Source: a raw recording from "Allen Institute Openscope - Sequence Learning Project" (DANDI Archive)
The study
Head-fixed mice passively watch three 2 s natural movie clips (A, B, C: greyscale close-ups of mice and their surroundings) while two-photon microscopy images four visual cortical areas at two depths each. Sessions in random order precede and follow training on the fixed sequence A-B-C. The collection was made to ask whether cortical neurons come to predict a learned sequence, and whether this is common to several areas.

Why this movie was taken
It is one excerpt of many, not chosen for its content, from a random-order session after 3 recorded training sessions, 11 min in. Awake male mouse 684475, 108 days old, Cux2-CreERT2;Camk2a-tTA;Ai93(TITL-GCaMP6f); V1, 165 µm deep. GCaMP6f in upper-layer excitatory neurons brightens when a cell fires. Left: fluorescence, fixed contrast. Right: same field as dF/F against each pixel's median in this clip, 0 to +39%; flickering speckle is noise. Pixels 1.21 µm; 142 frames, about 0.42 s apart, each averaging 4 raw frames, smoothed; 0 to 59.26 s. Onsets (s): grey 0.7, 4.7, 18.8, 28.8, 32.8, 36.8, 40.8, 44.8, 52.8; A 12.8, 14.8, 16.8, 26.8, 38.8, 46.8, 48.8, 54.8, 58.8; B 2.7, 6.7, 8.7, 10.7, 30.8, 34.8, 42.8, 50.8; C 20.8, 22.8, 24.8, 56.8. B is already on at 0 s. Recorded running speed is 0 throughout. Brief events are blurred by averaging; steady brightness does not show on the right.

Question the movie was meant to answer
Which cells in this field change brightness, when, and does it relate to the clip or grey screen being shown?

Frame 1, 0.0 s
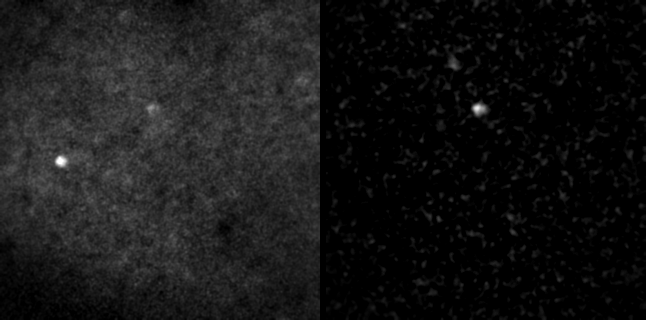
Layer 2/3 excitatory neurons of primary visual cortex fill this field, 165 µm down in an awake, stationary mouse. They combine thalamocortical drive relayed largely through layer 4 with input from neighbours and higher areas, while local inhibition keeps firing sparse. Each spike opens voltage-gated calcium channels, and calcium binding brightens GCaMP6f within tens to hundreds of milliseconds; the signal then decays over several hundred milliseconds, so it outlasts the firing. Randomly ordered clips and grey screens will test which cells follow particular images. Because this animal was trained on A-B-C, cells might also carry expectations, but one excerpt with few repeats cannot establish that.

At this moment, late in clip B, the population is mostly quiet. One neuron in the upper-central field is clearly active, its compact soma-sized signal well above its own median and visible in raw fluorescence too. A fainter patch nearby, toward the upper edge, may be a second, weakly active cell. The brightest cell, toward the left edge, shows no dF/F rise, so its fluorescence is near its usual level; probably it has high indicator expression or persistently raised calcium. Whether the active neuron responds to B or fires spontaneously needs later B presentations, since its onset preceded the movie.

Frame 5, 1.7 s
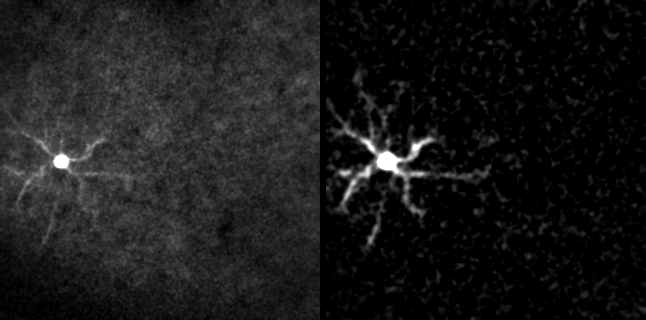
During the grey screen, the brightest neuron, near the left edge, has fired a strong burst, with only a slight rise at 1.3 s before the surge by 1.7 s. Calcium lights its soma and several radiating, probably basal, dendrites together. Probably back-propagating action potentials opened voltage-gated calcium channels throughout the arbor; local dendritic spikes could contribute, but their order cannot be resolved here. This large rise shows that its indicator was not saturated, and the visible fine branches favour high expression, though raised resting calcium remains possible.

Activity passed through other cells first. The upper-central neuron fell back to baseline by 0.4 s, as two others, one near the left edge and one more central, brightened. Both peaked around 0.8 s and had largely faded by 1.3 s. Their rise began before B gave way to grey at 0.7 s, so grey onset did not trigger it. The large burst came about 1 s into grey, so it may be spontaneous or a late offset response; repeats must decide.

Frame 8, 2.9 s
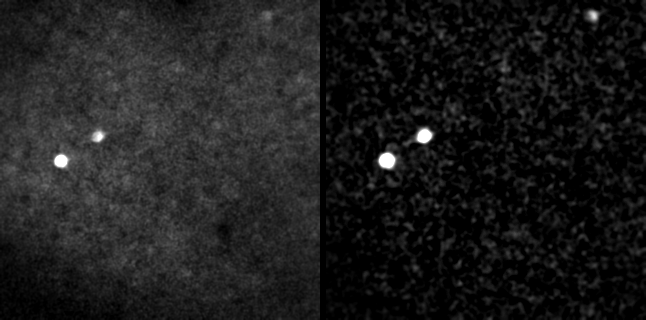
The bursting neuron is clearing calcium, fastest in its dendrites. Their signal was much weaker by 2.1 s and almost gone by 2.5 s, while the soma stays above the display ceiling at 2.9 s. Thin processes have more membrane per volume, so pumps and exchangers probably clear them sooner. The soma also rose further, and may still be firing, so its persistence does not by itself show continued spiking.

Meanwhile, a neighbour just beyond it has become active, faintly at 2.5 s and strongly at 2.9 s. It lies along the path of a previously lit dendrite, but its compact, soma-sized rise as that dendrite faded marks it as a separate cell; proximity does not show that one drives the other. Clip B began at 2.7 s, and frame averaging leaves unclear whether this neighbour's rise preceded it. A weaker cell near the upper right edge first appears at 2.9 s, making it a better candidate for a B-onset response, pending repeats.

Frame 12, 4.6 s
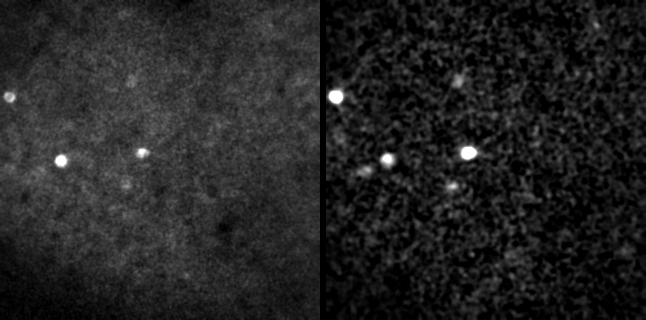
Late in clip B, several neurons become active after a quiet middle stretch. By 4.6 s, 1.9 s into the clip, a left-edge cell and a central cell have brightened sharply, with weaker rises in an upper-central cell, one below the central neuron and one beside the burster. The strong pair's positions match the two cells that peaked near 0.8 s, about 2.1 s after the previous B onset, so they probably share drive from B's closing images. Grey begins at 4.7 s and averaging may straddle it, but that earlier rise began before grey, which favours the clip over an offset response. Two repeats remain weak evidence.

The burster's neighbour faded by 3.4 s and was almost gone by 3.8 s, as expected after a brief burst. The upper-right cell had also vanished by 3.4 s. The burster's soma dropped visibly below the display ceiling only by 4.6 s, so it probably carried a larger calcium load or kept firing.

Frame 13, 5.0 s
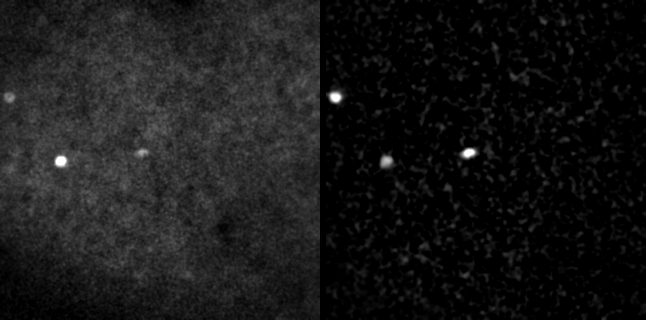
The late-B group is falling quiet as grey replaces the clip. By 5.0 s, about 0.3 s into grey, the left-edge and central neurons have dimmed but stay well above baseline, while the three weaker cells have sunk into the noise. Drive has probably dropped, leaving pumps and exchangers to clear calcium and GCaMP6f to release it. The weak cells probably fired only a few spikes, so their small signals vanish first. No cell newly brightens, so this grey onset has not yet evoked a visible response.

Between cells, dF/F also drops across the field. Neuropil, the mesh of axons and dendrites, may be less active once the clip ends, but a slight focus shift or a change in screen light leaking into the detector could do the same, and would exaggerate the cells' fading slightly.

The burster's soma keeps declining without a new burst. Its first surge came about 1 s into grey, so the next second tests an offset response.

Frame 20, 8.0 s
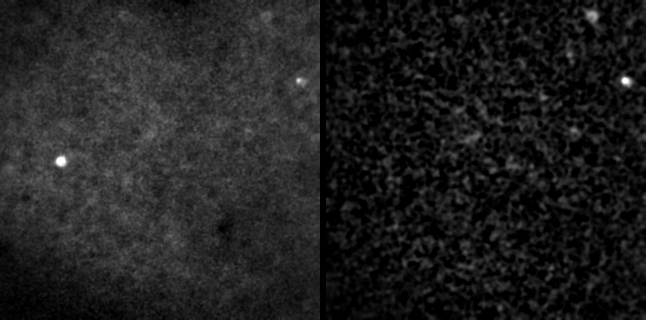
A right-edge neuron has joined in partway through B and the upper-right cell fires again, while the grey period passed without any new somatic response. The strong late-B pair dimmed to faint traces by 5.5 s and was gone by 5.9 s, as expected when firing stops and calcium is cleared. The burster did not fire again about 1 s into this grey, which weakens the offset idea and makes its first surge more likely spontaneous. Its soma returned to near baseline only by about 7.6 s, much slower than GCaMP6f's usual decay, so tapering firing or a heavy calcium load probably prolonged it.

B restarted at 6.7 s, yet neither the upper-right cell nor the burster's neighbour was visibly active by 7.1 s, arguing against a reliable B-onset response. By 7.6 s dF/F had risen between cells, perhaps from neuropil activity, though light leak or focus remains possible. At 8.0 s, 1.3 s into B, the right-edge neuron fires strongly and the upper-right cell more weakly. Its event at 2.9 s came just after B's onset, so its firing has no fixed place in the clip. The same phase of the previous B was quiet, so neither cell is yet tied to it.

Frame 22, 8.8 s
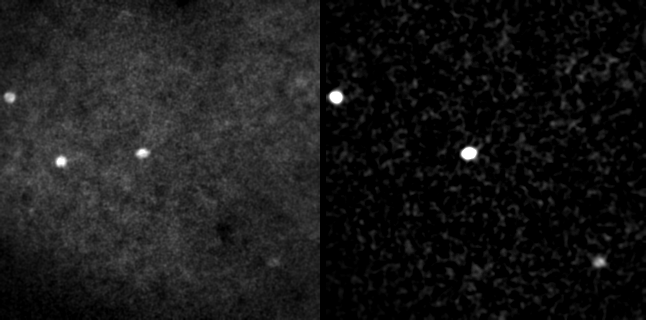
The left-edge and central neurons fire together again as B closes, the third time in three presentations, which strengthens the case that they share drive from its final images. The central cell leads, already strong at 8.4 s, about 1.7 s into B, when its partner is only beginning to brighten; by 8.8 s both are above the dF/F ceiling. Here another B follows directly at 8.7 s, so the coming grey screen is not needed for this response. Coupling between the two cells is possible, but a similar preference for the late images is enough to explain it.

The right-edge and upper-right neurons have fallen close to baseline by 8.4 s, consistent with brief firing. A faint cell beside the burster appears only at 8.4 s, and a lower-right neuron weakly at 8.8 s, without an established link to B. The signal between cells drops again, this time without grey, so grey cannot be its only cause; neuropil activity, screen light and focus all remain possible.

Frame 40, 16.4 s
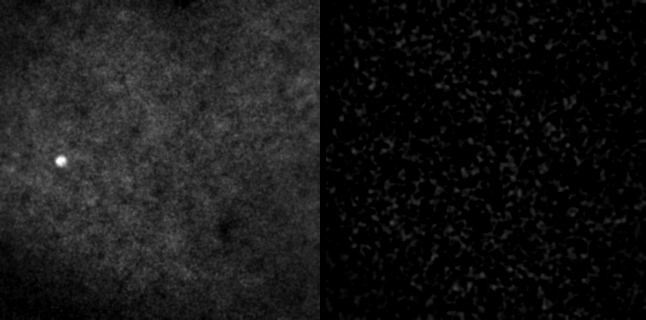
The left-edge and central neurons respond at the close of both further B clips and stay silent through the A samples, so their drive looks selective for B's final images. At 10.5 s, 1.8 s into B, the central cell is strongly active and its partner weaker; at 12.6 s, 1.9 s into the next B and before A starts, the central cell is again ahead, fitting the earlier lag. Both of these B clips directly followed another B, and both responses were weaker than the one at 8.8 s, which could reflect adaptation or ordinary variability. B has now been followed by grey, by B and by A, so the response does not depend on what comes next. Neither cell brightens as the first A closes at 14.3 to 14.7 s, arguing against a late-A response.

Other firing is sparse. A neuron below the burster is active at 11.3 s, early in B, and the same or an adjacent one at 15.6 s, 0.8 s into A. An upper-central neuron brightens at 15.1 s, 0.3 s into the second A; at that phase of the first A it was at most faint. The burster stays near baseline. Signal between cells is again higher early in B than late, consistent with neuropil following the clip or with screen light.

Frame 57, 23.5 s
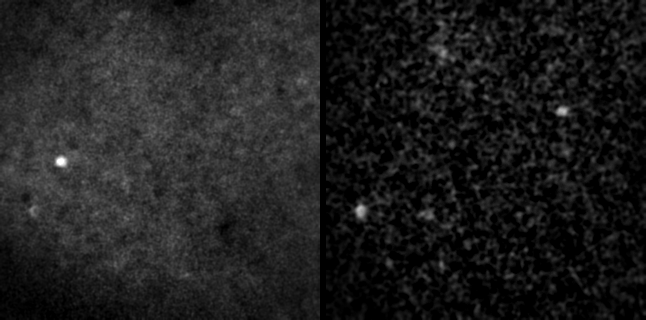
The burster fires again around the change from the third A to grey, and other neurons take turns as C begins. Its soma was still at baseline at 18.5 s and bright by 18.9 s, about 0.1 s into grey, with nearby dendrites faintly lit. The onset falls within one averaged step, so it may lie in the last of A or the first of grey. The first burst surged 1 s into grey after B, and the grey at 4.7 s brought none, so spontaneous firing remains likely. This event peaked near 30% dF/F, below the ceiling that the first exceeded for about 2 s, and its calcium is nearly cleared by 20.2 s, so fewer spikes probably left less to clear.

A right-of-centre neuron brightens in grey, faintly at 20.2 s and strongly by 20.6 s, so C, which starts at 20.8 s, did not evoke it. In the first C, a right-side neuron fires at 21.4 s, 0.6 s in. At 21.9 s a neuron below the burster near the left edge responds strongly, with a weaker one between it and the field centre. Both are near baseline by 23.1 s. As the second C begins, the right-side neuron fires again, and by 23.5 s, 0.7 s into it, the left-edge one is rising anew. Successive C images probably drive them in turn. Signal between cells also rises early in the second C, so that rise is not specific to B.

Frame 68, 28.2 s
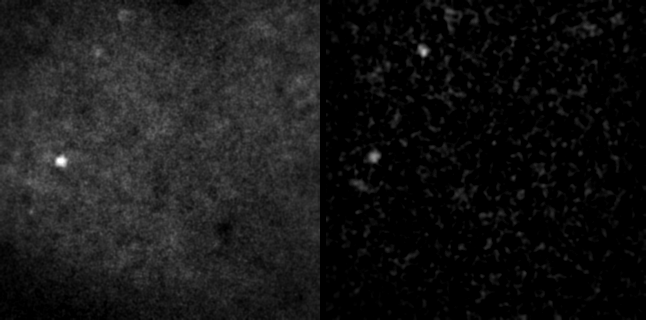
Three neurons have now fired in all three consecutive C clips, making them this field's best candidates for C-driven activity. The strongest, near the left edge below the burster, rose 0.7 s into the second C and was above the dF/F ceiling at 24.0 and 24.4 s; in the third it was up by 25.6 s, 0.8 s in, and nearly dark by 26.5 s. Images around 1 s into C probably drive it. Its third response came at the same phase but reached only about 40% of the earlier two in raw fluorescence, which could reflect adaptation or ordinary variability. A weaker neuron between it and the field centre brightens with it at 24.0 and 25.6 s. The right-side cell fires first, strongly at 25.2 s, 0.4 s into the third C, and overlaps with the left-edge neuron at 25.6 s before fading, so activity passes between them as images change. An upper-central cell joins at 25.2 s.

In A, the upper-central neuron seen at 15.1 s brightens weakly at 27.3 s, 0.5 s into the clip, so it has twice fired soon after A began. Late in A, at 28.2 s, an upper-left neuron and a cell beside the burster brighten, while the burster stays near baseline; neither is yet tied to A.

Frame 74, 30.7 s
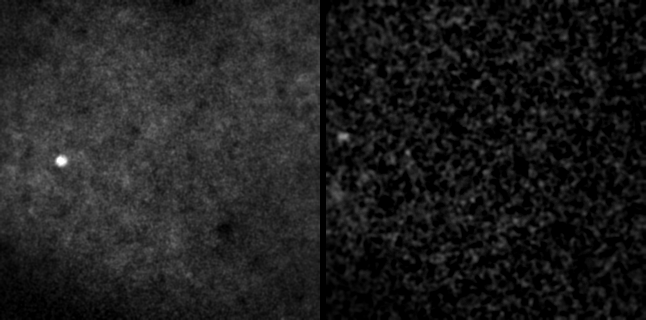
The population falls largely quiet as A ends, then shows only sparse firing through grey. The upper-left neuron and the cell beside the burster are already at background by 28.6 s, while A is still on, so both probably fired only briefly. Signal between cells dipped then too, which exaggerates their fading. At 29.0 s, just after grey onset, two lower-field cells may brighten weakly, gone by 29.4 s.

The burster stays near baseline throughout the grey, further weakening the offset idea. A small cell near the left edge appears faintly at 30.3 s and more clearly at 30.7 s. Its rise began before B's onset at 30.8 s, so B did not start it; spontaneous firing is likelier, and one event cannot show anticipation.

Signal between cells climbs from 29.4 to 30.7 s under an unchanging grey screen, so light leaking from the screen cannot explain this rise; spontaneous neuropil activity or a slight focus shift could.

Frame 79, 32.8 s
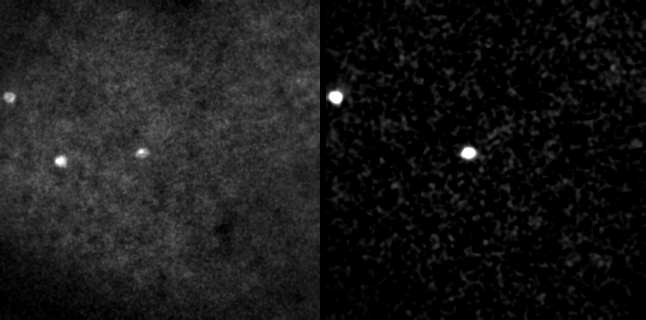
The left-edge and central neurons fire together as B closes, for the sixth time in six B endings, so their tie to its final images is now strong. Both are dark at 32.4 s, 1.6 s into B, and above the dF/F ceiling by 32.8 s. They had gone 18 s without B, and this one followed grey, so neither recent repetition nor a preceding B is needed. The central cell's earlier lead is not visible here; a short lag could fall within one averaged frame. Grey begins only now, too late to explain such developed calcium.

Earlier in B, activity is weak. A thin, curved structure in the lower right-central field lights at 31.1 s and lingers at 31.5 s, probably a dendrite crossing the plane. Two faint cells flanking the burster appear only at 31.5 s, without a clear link to B. The small left-edge cell is gone by 31.1 s. Signal between cells falls just after B starts, so its rise does not reliably follow clip onset.

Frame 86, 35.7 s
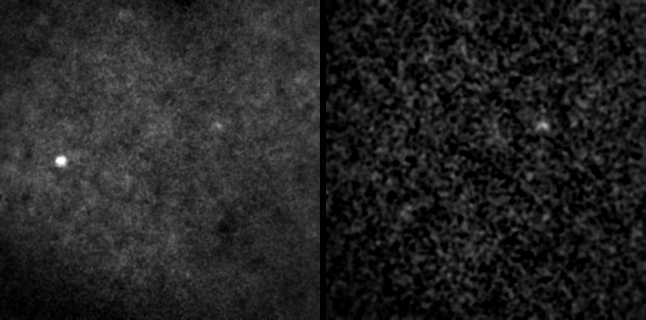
The late-B pair stops firing and clears its calcium once grey replaces the clip. At 33.2 s, 0.4 s into grey, the left-edge neuron is still bright while the central one is already dim; by 33.6 s the first is a faint trace and the second is at background. The central cell probably stopped firing sooner, fitting its earlier lead in some repeats, although a smaller calcium load would also make it fade first.

The rest of the grey is quiet in the frames sampled. The burster again stays near baseline, so grey after B does not reliably trigger it.

B restarts at 34.8 s. A faint soma-sized signal near the left edge appears only at 34.9 s, too brief to tie to onset. By 35.7 s, 0.9 s into B, a right-of-centre neuron is moderately active, without an established B link. Signal between cells rises across the field from 35.3 s, as at the same phase of the B that began at 6.7 s. This fits clip-driven neuropil, but screen light or focus could also explain it.

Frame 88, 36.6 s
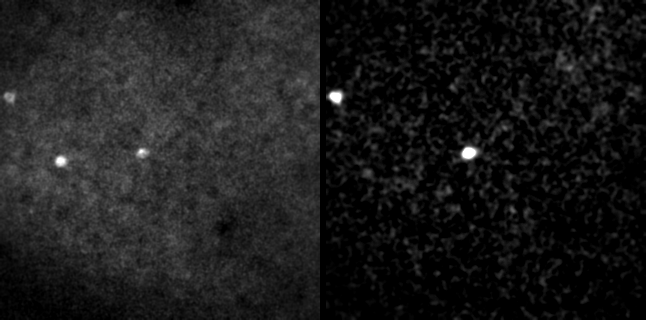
The left-edge and central neurons fire together for the seventh time in seven B endings, so B's closing images drive this pair very reliably. Both are dark at 36.1 s, 1.3 s into B, and above the dF/F ceiling by 36.6 s, before grey begins at 36.8 s. The response returns 4 s after the last one with no obvious loss, although display saturation could hide modest adaptation. Any lead by the central cell again falls within one averaged frame.

Other neurons take brief turns beforehand. The right-of-centre cell is gone by 36.1 s, when a weak cell beside the central neuron and a right-edge cell appear; both are gone by 36.6 s. This right-edge cell lies well away from the one that fired 1.3 s into an earlier B, so they are separate neurons, each active once at this phase and neither yet tied to B. Signal between cells falls late in B again, consistent with clip-following neuropil, though screen light or focus remains possible. The burster stays near baseline.

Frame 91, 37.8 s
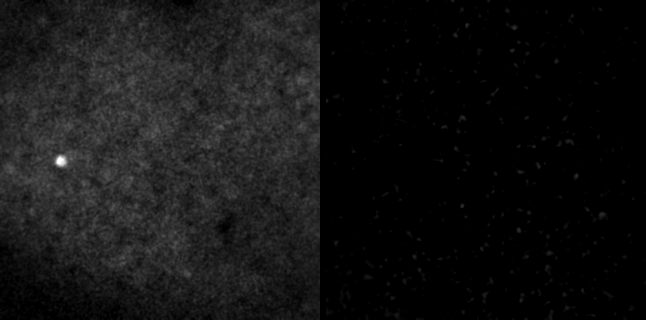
The late-B pair stops firing and clears its calcium after grey begins at 36.8 s. At 37.0 s both somata are still above the dF/F ceiling, but the central neuron has already dimmed in raw fluorescence while its left-edge partner has barely changed. This again suggests that the central cell stops sooner, or carries a smaller load. By 37.4 s both are faint, and by 37.8 s both are gone, a decay compatible with GCaMP6f once spiking ends.

A weak upper-central patch appears only at 37.0 s, too brief and faint to call a grey-onset response. The burster shows no dF/F rise 1 s into grey, so an offset response after B is again not seen.

Signal between cells keeps falling through 37.8 s, which exaggerates the pair's fading. The screen stays grey after onset, so changing screen light cannot easily explain the later part of this drop; declining neuropil activity or a slight focus shift could.

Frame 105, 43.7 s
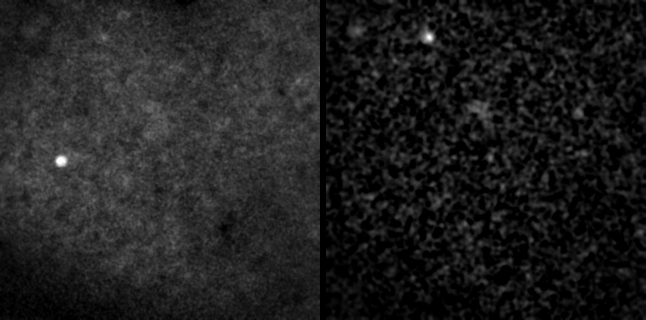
The late-B pair stays dark as this A closes at 40.8 s, which supports its selectivity for B's final images. An upper-left neuron is weakly active at 38.7 s, late in grey, and the same soma is strongly active at 42.9 s. It was already faint at 42.5 s and B began only at 42.8 s, so this firing started during grey. Both events fall at the end of grey, but two cannot separate expectation of a clip from spontaneous firing.

The upper-central neuron active soon after earlier A onsets brightens weakly at 39.1 s, 0.3 s into this A, so it is becoming a candidate for A's first images. At 39.9 s, mid-A, a cell cut by the field's upper-left edge fires strongly, and the C-responsive neuron near the left edge below the burster brightens moderately. The position matches, so that neuron is not strictly exclusive to C, although its C responses are far larger.

By 43.7 s the upper-left neuron is dark and a separate neuron nearer the upper edge is active. Signal between cells rises again at this phase of B, and more weakly mid-A, consistent with clip-driven neuropil, though screen light or focus remain possible. The burster stays near baseline.

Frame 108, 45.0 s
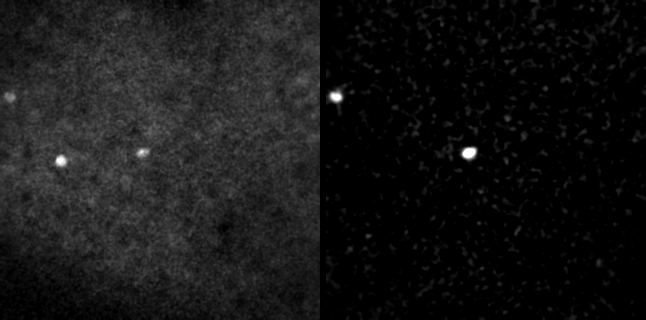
The left-edge and central neurons fire together for the eighth time in eight B endings, confirming how dependably B's closing images drive them. Both are dark at 44.1 s, 1.3 s into B, and above the dF/F ceiling by 44.6 s, before grey begins at 44.8 s. With the intervening A not driving them, this supports feature selectivity rather than a general response to a clip ending. At 45.0 s both somata remain bright, as lingering calcium would produce, while the central cell has begun to dim in raw fluorescence, fitting its earlier fading. A faint process below the left-edge soma may be its dendrite.

The upper-edge neuron fades by 44.1 s and is gone by 44.6 s, consistent with brief firing. A diffuse upper-central signal at 43.7 and 44.1 s is probably dendrites or a soma slightly out of focus. Signal between cells falls from 44.6 s, before grey, and further by 45.0 s; neuropil, screen light and focus remain possible. The burster stays near baseline.

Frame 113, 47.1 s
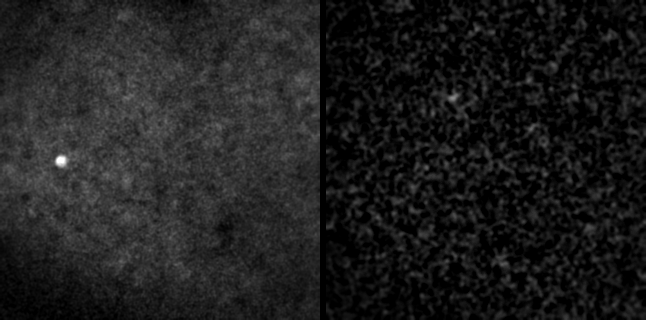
The late-B pair stops firing and clears its calcium during grey, but this time the left-edge neuron fades first. It is at background by 45.4 s, 0.6 s into grey, while the central neuron is still faintly visible, and both are dark by 45.8 s. This weakens my earlier view that the central cell generally stops sooner: the order varies, probably with each cell's spike count and timing on each repeat.

The remaining grey is nearly silent. A weak soma-sized signal below the burster, toward the field centre, appears at 46.2 and 46.7 s and is gone by 47.1 s; it began before A's onset at 46.8 s, so spontaneous firing is likely. The upper-central neuron brightens weakly at 47.1 s, 0.3 s into A. It did the same within 0.5 s of three earlier A onsets, at 15.1, 27.3 and 39.1 s, and has been clearly lit at no other time, so A's first images probably drive it. The burster stays near baseline.

Signal between cells climbs from 45.8 s through 46.7 s under unchanging grey, as it did around 30 s. Screen light cannot explain that rise; recovering neuropil activity or a slight focus shift could.

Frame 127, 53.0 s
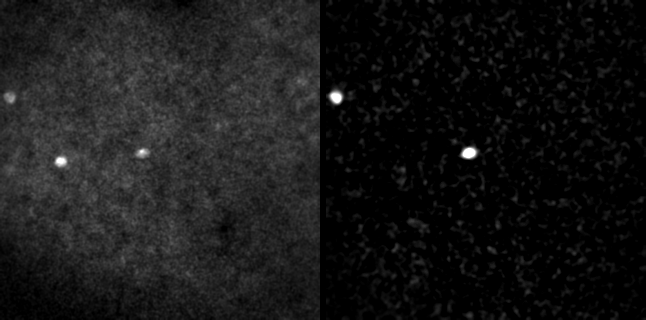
The left-edge and central neurons fire together for the ninth time in nine B endings, again with selectivity for B's closing images. Both are dark at 52.1 s, 1.3 s into B, and strongly active at 52.5 s, 1.7 s in and before grey begins at 52.8 s, so the clip and not the grey starts their firing. The central cell is then nearer its peak than its partner, as in several earlier repeats; by 53.0 s both are above the dF/F ceiling. Neither cell is lit at 50.9 s, only 0.1 s after the second A ended, which is strong evidence against a late-A response.

During that second A, a neuron near the upper right edge is active from 49.2 to 50.0 s and gone by 50.9 s, so it probably kept firing for part of the clip. It was dark at 0.3 and 1.1 s into the preceding A, so A does not drive it reliably. The right-edge neuron that fired at 8.0 s is weakly active again at 51.7 to 52.1 s, about 1 s into B, but it was quiet in most B clips. Signal between cells also differs between these two A clips at about 1.1 s, which nearly identical screen light cannot easily explain; neuropil activity or focus could. The burster stays near baseline.

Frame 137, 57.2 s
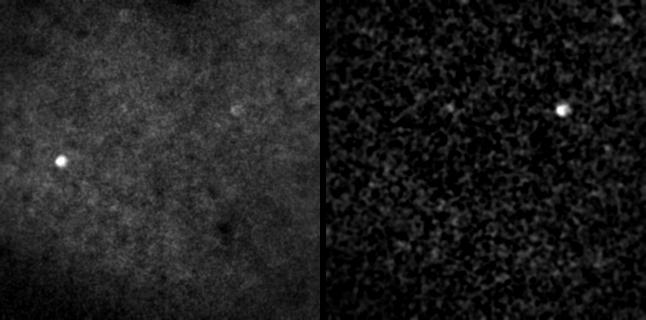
A right-side neuron fires strongly as C returns, with a soma-sized signal at 57.2 s, 0.4 s into the clip. It was at baseline at 56.7 s, just before C began, and has now fired in the first 0.8 s of all four C presentations, making C's early images its likely drive. A weak upper-central cell joins it, as at 25.2 s.

During the preceding grey, the late-B pair had cleared its calcium by 53.8 s. Several branching processes then brightened at the left edge, faint at 53.8 s, clear at 54.2 s and mostly gone by 55.1 s. The burster's soma showed no rise, so these are probably dendrites of a neuron outside the field or plane, firing spontaneously; local dendritic events remain possible. The burster's neighbour fired at 54.6 s, still in grey, its first clear event since 2.9 s; with no shared stimulus, this is probably spontaneous too.

As A runs, the upper-central neuron linked to A's start is weakly active at 55.1 s, 0.3 s in, and the cell cut by the upper-left edge fires at 55.5 s, 0.7 s in, both near phases at which they fired in earlier A clips. The late-B pair is dark 0.4 s after A ended, again arguing against a strong late-A response.

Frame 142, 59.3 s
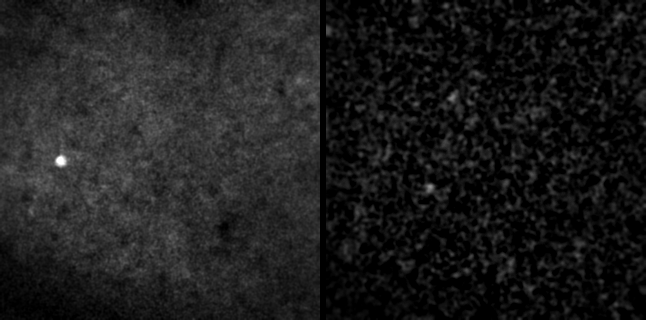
The left-edge neuron below the burster fires again in C, giving a response in all four C presentations and making images around 1 s into C its likely drive. It is weakly active at 57.6 s, 0.8 s into the clip, and far above the dF/F ceiling by 58.0 s, when short processes beside the soma also light, probably proximal dendrites invaded by back-propagating spikes. Its weaker companion toward the field centre brightens with it, as in the other C clips. The processes fade by 58.4 s, the soma dims by 58.8 s as A begins, and its calcium is nearly cleared by 59.3 s. This strong response after about 30 s without C fits recovery from adaptation, but ordinary variability would explain it too.

The right-side cell stays bright at 57.6 s, is faint at 58.0 s and gone by 58.4 s, repeating the early-to-middle handover as C's images change. The late-B pair stays dark as C closes, supporting its preference for B. At 59.3 s, 0.5 s into A, the upper-central neuron is weakly active again, the sixth A clip in which it has clearly fired soon after onset. These responses fit image selectivity; the clip gives no clear evidence of learned sequence prediction.

